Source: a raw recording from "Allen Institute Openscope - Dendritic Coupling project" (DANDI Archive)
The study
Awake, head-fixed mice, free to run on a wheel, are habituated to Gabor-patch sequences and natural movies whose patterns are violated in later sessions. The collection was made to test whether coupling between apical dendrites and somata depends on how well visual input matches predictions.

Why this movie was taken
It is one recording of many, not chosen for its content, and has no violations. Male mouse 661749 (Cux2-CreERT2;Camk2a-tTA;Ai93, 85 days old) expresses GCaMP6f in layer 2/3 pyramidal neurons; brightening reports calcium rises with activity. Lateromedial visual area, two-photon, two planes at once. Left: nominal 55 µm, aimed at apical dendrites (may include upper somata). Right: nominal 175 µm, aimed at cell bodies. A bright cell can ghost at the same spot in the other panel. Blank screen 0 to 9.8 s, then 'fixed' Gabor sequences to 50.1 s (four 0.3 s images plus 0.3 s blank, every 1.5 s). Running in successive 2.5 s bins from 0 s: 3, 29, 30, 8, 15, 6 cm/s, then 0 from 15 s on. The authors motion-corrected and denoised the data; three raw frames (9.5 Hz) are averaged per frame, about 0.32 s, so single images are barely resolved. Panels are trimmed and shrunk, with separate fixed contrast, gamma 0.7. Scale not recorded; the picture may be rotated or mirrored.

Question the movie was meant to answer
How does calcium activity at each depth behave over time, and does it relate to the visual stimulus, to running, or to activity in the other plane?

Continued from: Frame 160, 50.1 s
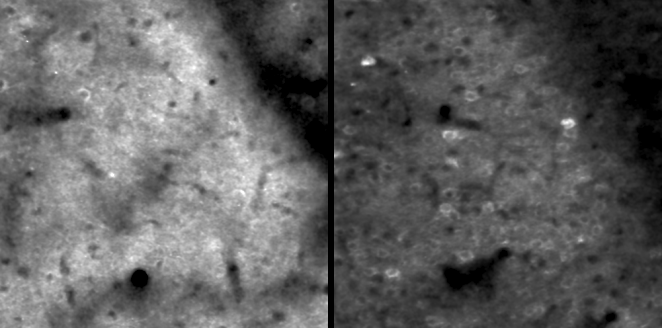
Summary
Layer 2/3 pyramidal neurons combine local and feedforward input near their somata with feedback that, from other work, reaches their apical dendrites in layer 1. GCaMP6f reports the resulting calcium. Most of the time single cells burst in turn, on the blank screen and during Gabors alike; one deep soma fired near 8.2, 11.7, 32 and 39.1 s. Two network-wide surges broke this pattern. The first, at 2.5 to 3.2 s, came with running onset and was brief. The second, larger one began at 37.8 s at rest, peaked at 38.5 s and decayed over about 4 s, with many deep cells active. Neuropil rose in both planes each time. The first Gabors recruited no visible wave, but after 38 s neuropil in part of the field rose early in every sequence. An edge neuron burst at about 16.1, 17.5, 22.7, 26.3 and 36.3 s, its dendrites clearing calcium faster than its soma. Shallow processes, probably dendrites, had brief events of their own, and several brightened together at 34.0 s.

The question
Partly answered. Overall activity in the two planes rises and falls together (neuropil correlation about 0.93), more than the 2 to 11% ghosting of single cells can explain. Running matters at its onset but does not sustain activity: neuropil was lowest near 5 s, at full speed. Stimulus locking depends on time. From 9.8 to 37 s no consistent response was measurable; from 38.3 s all eight sequences were followed by a neuropil rise within about 0.4 s, in both planes. A second Gabor recording of this mouse at rest showed similar locking throughout the Gabors but not on its blank screen. Coupling between a dendrite and its own soma remains untested, because apart from short basal or proximal branches no dendrite was traced to its soma.

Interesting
1. Visual locking of the neuropil appeared only after the surge at 37.8 s. A rise in arousal could have raised visual gain; such changes occur without running (PMC5105162). A shift in gaze that brought patches into the receptive fields could do the same. I am confident of the locking, not of its cause. Abnormal network events are reported in 1 of 7 mice of this genotype (PMC5604087), so the surge itself may not be normal arousal. Pupil and eye-position records would separate these.

2. One curved shallow dendrite fired at 39.1, 40.7, 43.7, 45.1 and 49.8 s, always roughly 0.8 to 1 s into a sequence, and a deep cell near the shade did so at 37.8, 40.8 and 49.8 s. Each may prefer a late Gabor. Confidence is moderate for the repetition and low for the drive, since both skipped sequences and were picked from many sites. Averaging over hundreds of sequences would settle it.

3. Several separated shallow processes brightened within about a third of a second at 34.0 s, while neuropil barely changed and the tissue did not shift. Shared layer 1 input could do this, as could a few widely branching cells. I am fairly sure of the event, not of its source; imaging feedback axons alongside the dendrites would test it.

